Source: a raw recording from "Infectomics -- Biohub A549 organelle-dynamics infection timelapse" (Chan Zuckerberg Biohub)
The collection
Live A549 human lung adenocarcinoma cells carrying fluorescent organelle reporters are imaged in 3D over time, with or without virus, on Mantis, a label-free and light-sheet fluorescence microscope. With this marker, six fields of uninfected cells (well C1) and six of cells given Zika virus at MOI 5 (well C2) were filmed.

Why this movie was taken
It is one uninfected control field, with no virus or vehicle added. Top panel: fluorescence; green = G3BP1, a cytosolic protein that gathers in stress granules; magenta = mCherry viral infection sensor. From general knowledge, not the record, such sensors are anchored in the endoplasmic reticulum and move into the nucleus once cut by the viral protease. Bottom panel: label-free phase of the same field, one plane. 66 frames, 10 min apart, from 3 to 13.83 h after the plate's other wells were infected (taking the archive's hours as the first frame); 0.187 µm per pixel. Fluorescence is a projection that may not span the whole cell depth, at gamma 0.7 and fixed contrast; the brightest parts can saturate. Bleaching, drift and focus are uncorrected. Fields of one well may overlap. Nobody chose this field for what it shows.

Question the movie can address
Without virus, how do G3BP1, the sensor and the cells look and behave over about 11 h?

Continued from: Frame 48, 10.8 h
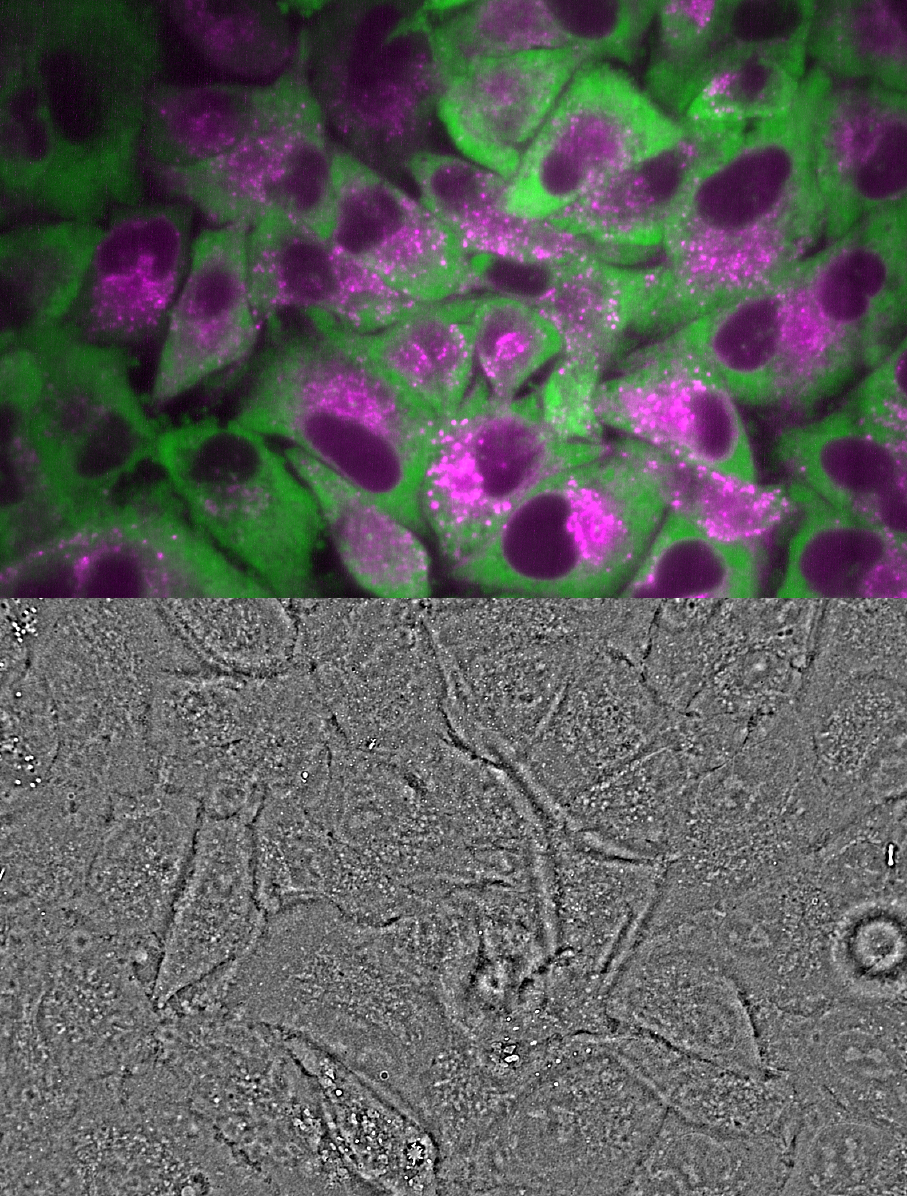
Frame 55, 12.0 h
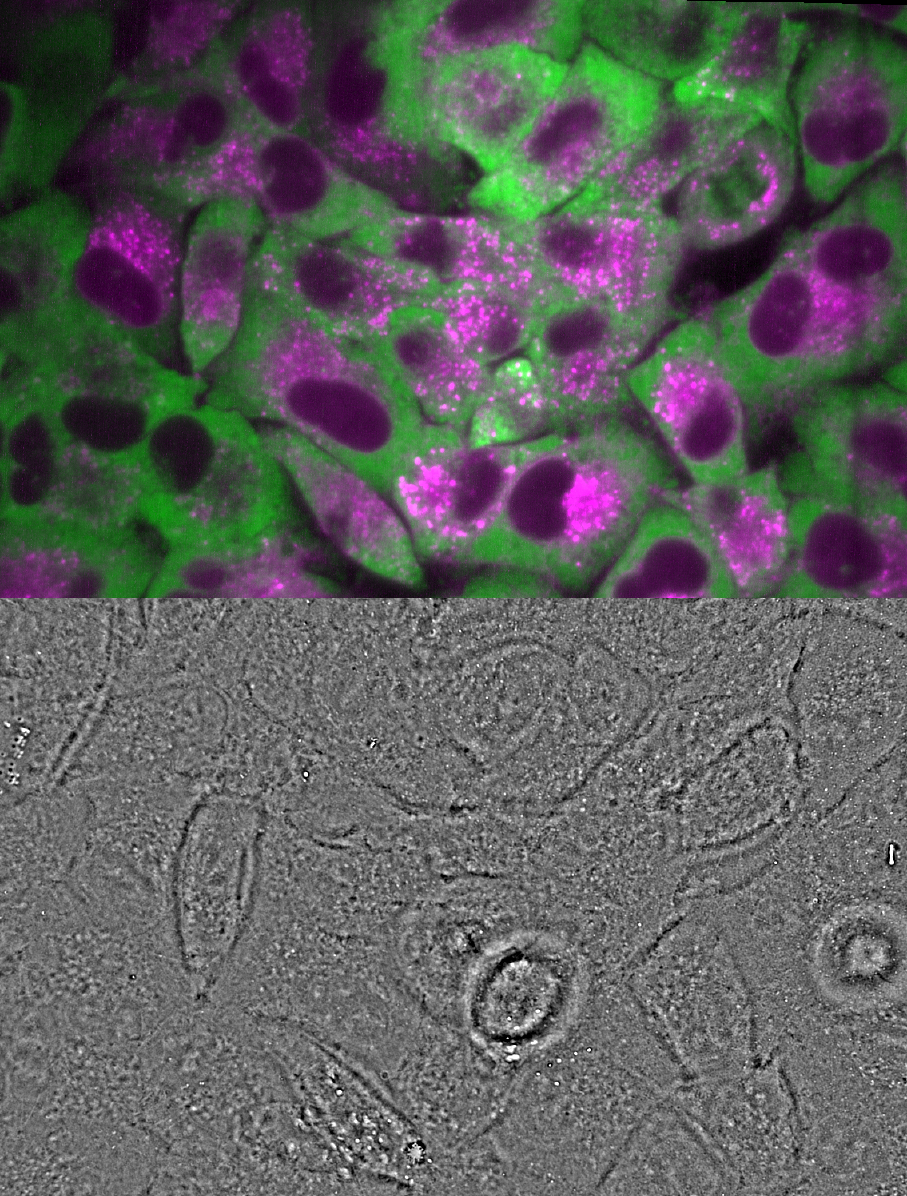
The sheet starts another mitosis while recent daughters finish respreading. The large-nucleus cell beside the G3BP1-bright group is still flat at 11.7 h; by 11.8 h its nuclear boundary fades, and at 12.0 h it is rounded, leaving bare space below. Puncta ring a G3BP1-filled centre flanked by two dark bars, probably chromosome sets separating, although a prometaphase ring seen end-on is possible.

One daughter of the blebbing cell stays beaded until 11.3 h, then lies smooth-edged and flat by 11.7 h, while its sister is already smooth at 11.0 h. This is consistent with cortical tension relaxing after division, at different rates in the two cells. The central daughters' puncta move largely off their nuclei, supporting overlying compartments rather than nuclear sensor. In the puncta-rich daughter at the left group, the cluster shifts to the opposite side of the nucleus, probably as nucleus and centrosome region reorient.

The G3BP1-bright body without a visible nucleus compacts, its matching phase outline going from spindle to teardrop to a ring about 15 µm across. Probably its adhesions released and its cortex contracted. Its overlapping G3BP1 and sensor puncta could hide small granules; elsewhere none are clear.

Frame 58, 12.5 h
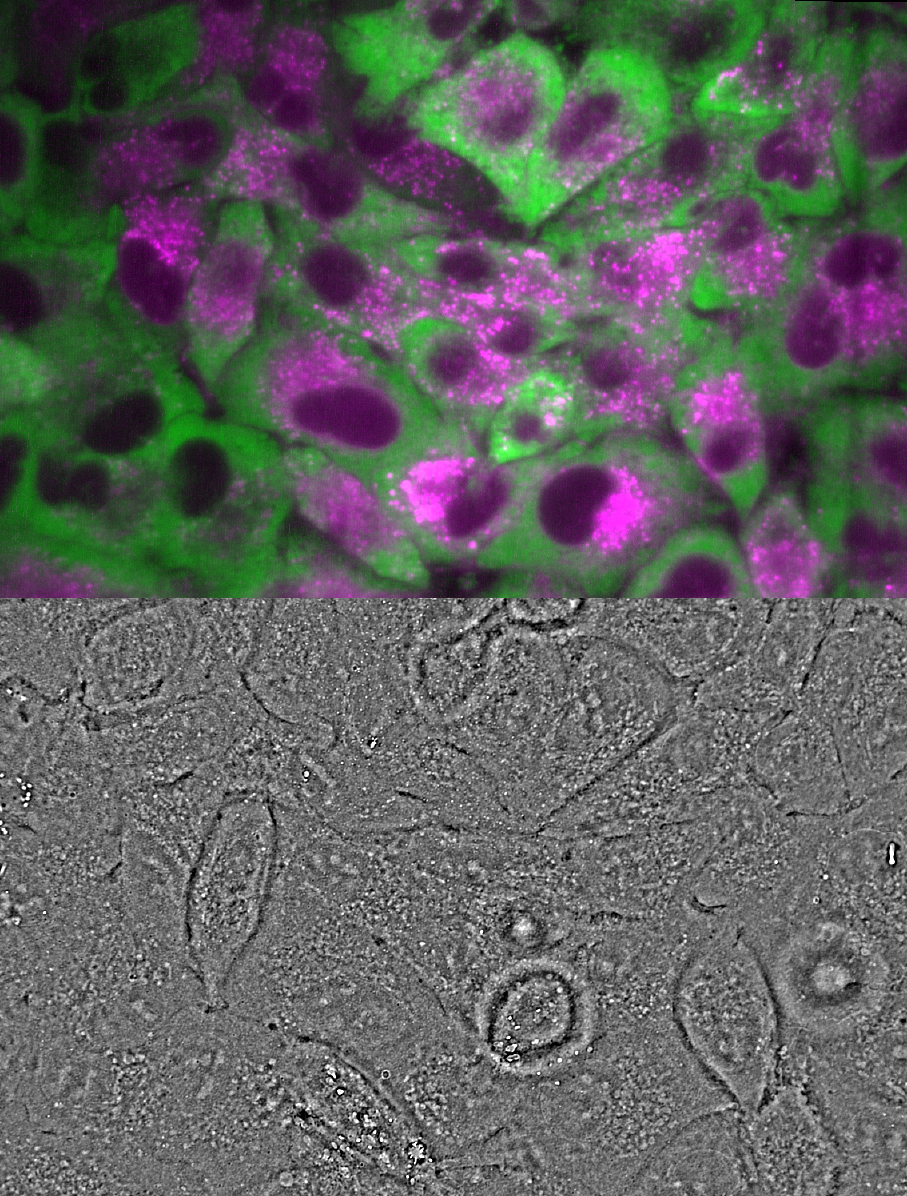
The dividing cell completes mitosis, and its daughters refill the bare space below it. By 12.2 h it is two daughters with small, lobed nuclei and puncta beside them, so the dark arcs at 12.0 h were more likely separating chromosome sets than a prometaphase ring. Both nuclei enlarge by 12.3 h, as expected when chromatin decondenses. The upper keeps a notch facing its puncta at 12.5 h, while the lower spreads over the former gap, leaving only a short crevice beside a G3BP1-bright lobe.

The compact body I described as lacking a visible nucleus shows a G3BP1-poor oval about 6 µm across by 12.5 h, with weak sensor signal. It may be a small nucleated cell, though a vacuole is possible. It stays phase-ringed, so it has not fully flattened.

The triangular cell to its side narrows into a spindle with stronger phase edges but an intact nucleus, consistent with contraction, and not yet evidence of mitosis. G3BP1 forms no clear granules, and the new nuclei show no unusual sensor signal.

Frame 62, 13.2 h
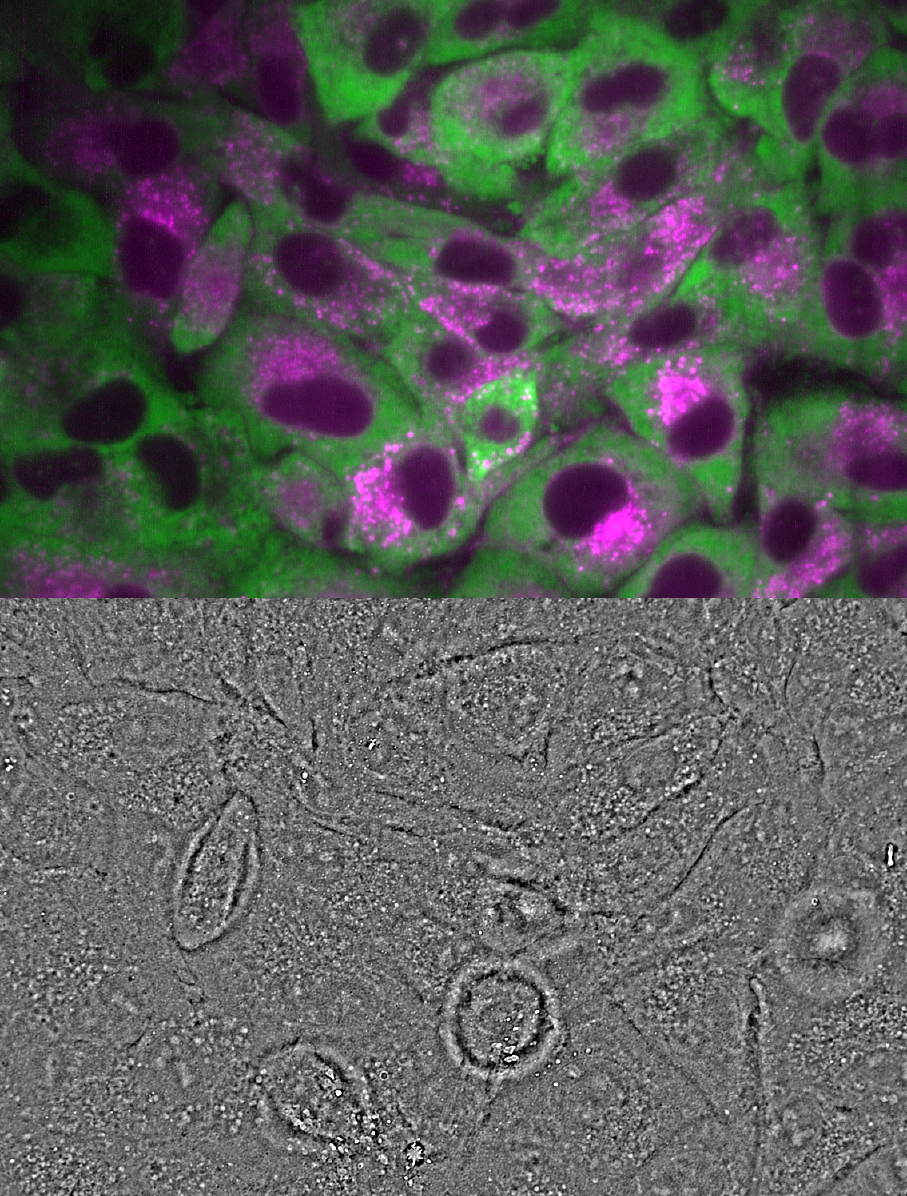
The sheet is mostly settling and spreading, with no completed division in this interval. The narrowed spindle beside the compact body reverses its contraction: by 13.0 h it is a flatter triangle with faded phase edges, and its sharp nucleus faces a compact puncta cluster. Its earlier narrowing was therefore probably a transient pull, not mitotic entry. A crevice widens along its far side, so closure remains reversible.

The compact body rounds up slightly by 12.8 h, then becomes angular. Its G3BP1-poor oval persists throughout, favouring a small nucleated cell over a transient vacuole, although its phase ring shows it is not yet flat.

Near the left group, a phase-bright spindle withdraws its lower process, and a granular cell below shortens, probably as adhesions release. Neither shows a clear nucleus or daughters. In the centre, a puncta-rich cell elongates and its nucleus blurs, from overlap or early mitosis. G3BP1 forms no clear granules, and no nucleus visibly gains sensor.

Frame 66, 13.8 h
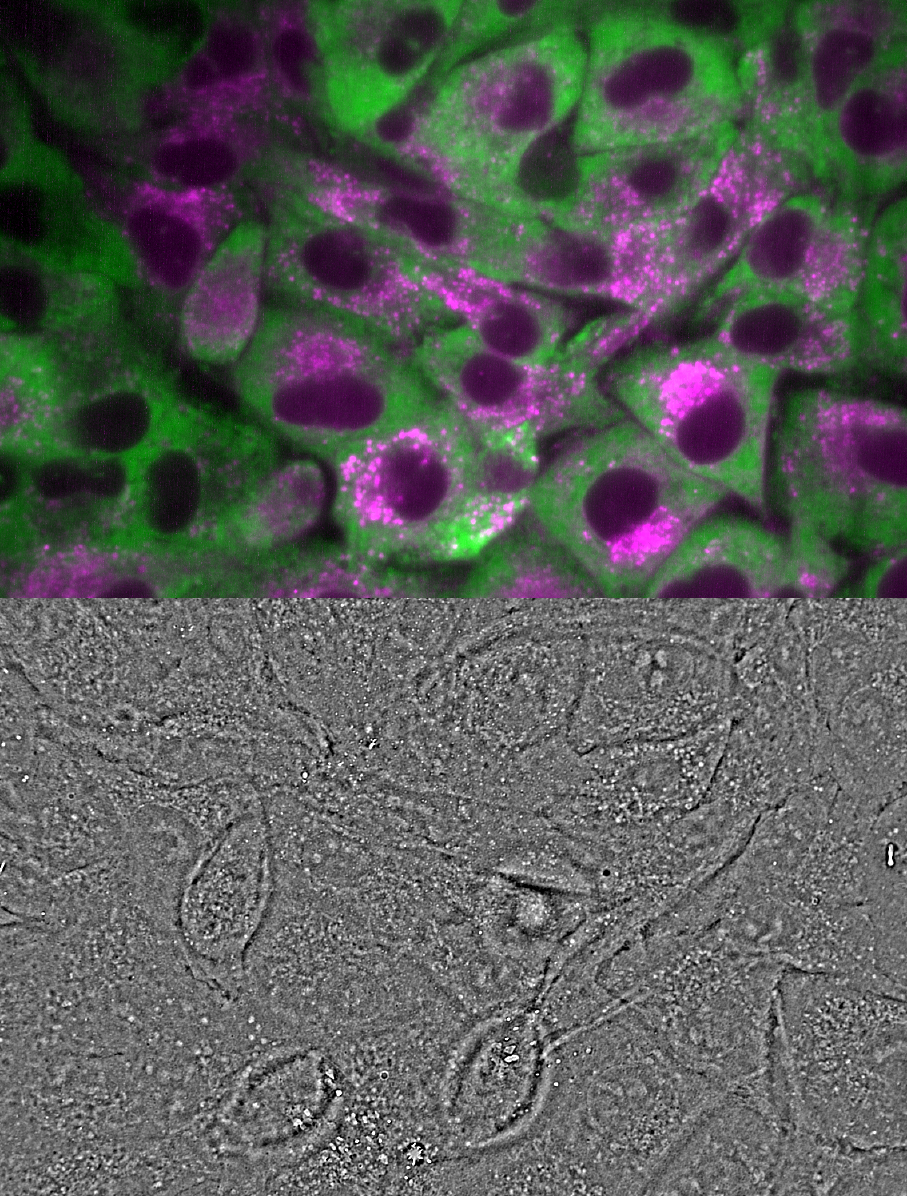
The sheet ends still remodelling, with no clear division in this interval. The compact body wedges itself between its neighbours: it narrows at 13.5 h, sends its G3BP1-bright lower lobe under the puncta-rich cell beside it, and by 13.8 h its phase ring has become a spindle. Its pale oval travels with it, strengthening the small-nucleated-cell reading. It is probably re-adhering and spreading.

The central puncta-rich cell shows an intact oval nucleus by 13.8 h, so its blur was overlap, not mitosis. Its neighbour's nucleus glides about 15 µm toward it, while crevices open along both. Between two G3BP1-bright cells above, a small gap swells into a smooth, teardrop-shaped pocket about 10 µm across, probably cell-free space under tension, though a vacuole is possible.

Over nearly 11 h without virus, cells repeatedly migrated and divided. G3BP1 formed no clear granules, while the sensor stayed mainly punctate, with only weak nuclear signal.

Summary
These uninfected A549 cells behave as a fluid, proliferating sheet. Crawling cells close spaces, while contraction and mitotic rounding reopen them. At 3.0 h the sheet borders a cell-free gap. A migrating cell and its spreading neighbours fill most of it by 4.0 h, then neighbours trade places through 5.3 h. From 5.3 to 12.2 h at least a dozen cells divide. G3BP1 enters the former nuclear area as the envelope breaks down, the cell rounds up, and daughters with small, often lobed nuclei respread into the space, as after the two-lobed cell of 7.0 h. By 10.8 h the sheet is crowded with smaller cells, some overlapping. From 12.5 to 13.8 h it keeps shifting without a clear new division. G3BP1 stays smoothly cytoplasmic, so visible stress-granule assembly accompanies neither migration nor mitosis. The bright sensor stays mainly in puncta, usually clustered beside the nucleus, and daughters inherit these compartments.

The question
The movie answers it partly. For G3BP1 the baseline is clear at this resolution: it is diffuse, varies between cells, and forms no obvious granules (3.0, 5.3, 7.0, 13.8 h). Dense puncta, overlap and limited projection depth could hide small ones. A thin sensor rim around many nuclei suggests a faint nuclear-envelope and ER pool, but no ER network resolves. No intact nucleus convincingly gains sensor, and the typical nuclear level shows no sustained rise from 3.0 to 13.8 h. Granular signal over young nuclei at 10.8 h later moved largely aside. A Zika-infected field at the same contrast shows several nuclei filled with sensor and a cell with G3BP1 granules by 10.8 h, so both changes would be visible here. Cells remain motile and divide, but one field gives no population rate, and roughly 20-min mitoses make me question the frame interval, and with it every speed.

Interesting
1. The sensor looks mainly punctate rather than reticular (3.0–13.8 h). mCherry may persist in lysosomes after turnover of the sensor. I am confident of the pattern, but not of the compartment. Lysosome, Golgi and ER co-labelling, plus blots for cleaved sensor, would test this.

2. Young nuclei are often notched or bilobed, with several notches facing the puncta clusters (6.5 h), and one notch turned with its cluster. A centrosome-Golgi region may indent soft new nuclei. I am moderately sure of the association but not of the cause. Label centrosomes, Golgi and lamins, then depolymerise microtubules after division.

3. Small G3BP1-bright cells repeatedly round, wedge between neighbours and spread without dividing. The long wedge (8.3–9.5 h) and the later compact body (9.7–13.8 h) are different, because the ring the wedge probably became and the body are visible together. The body is probably the upper-edge cell that rounded at 6.5 h. Both carry a pale oval, 6–9 µm in the body, that excludes G3BP1 and has sensor signal like nearby nuclei. I lean toward small nucleated cells, but out-of-focus light could fill a vacuole. A DNA dye, a membrane label and full-depth 3D tracking would decide.

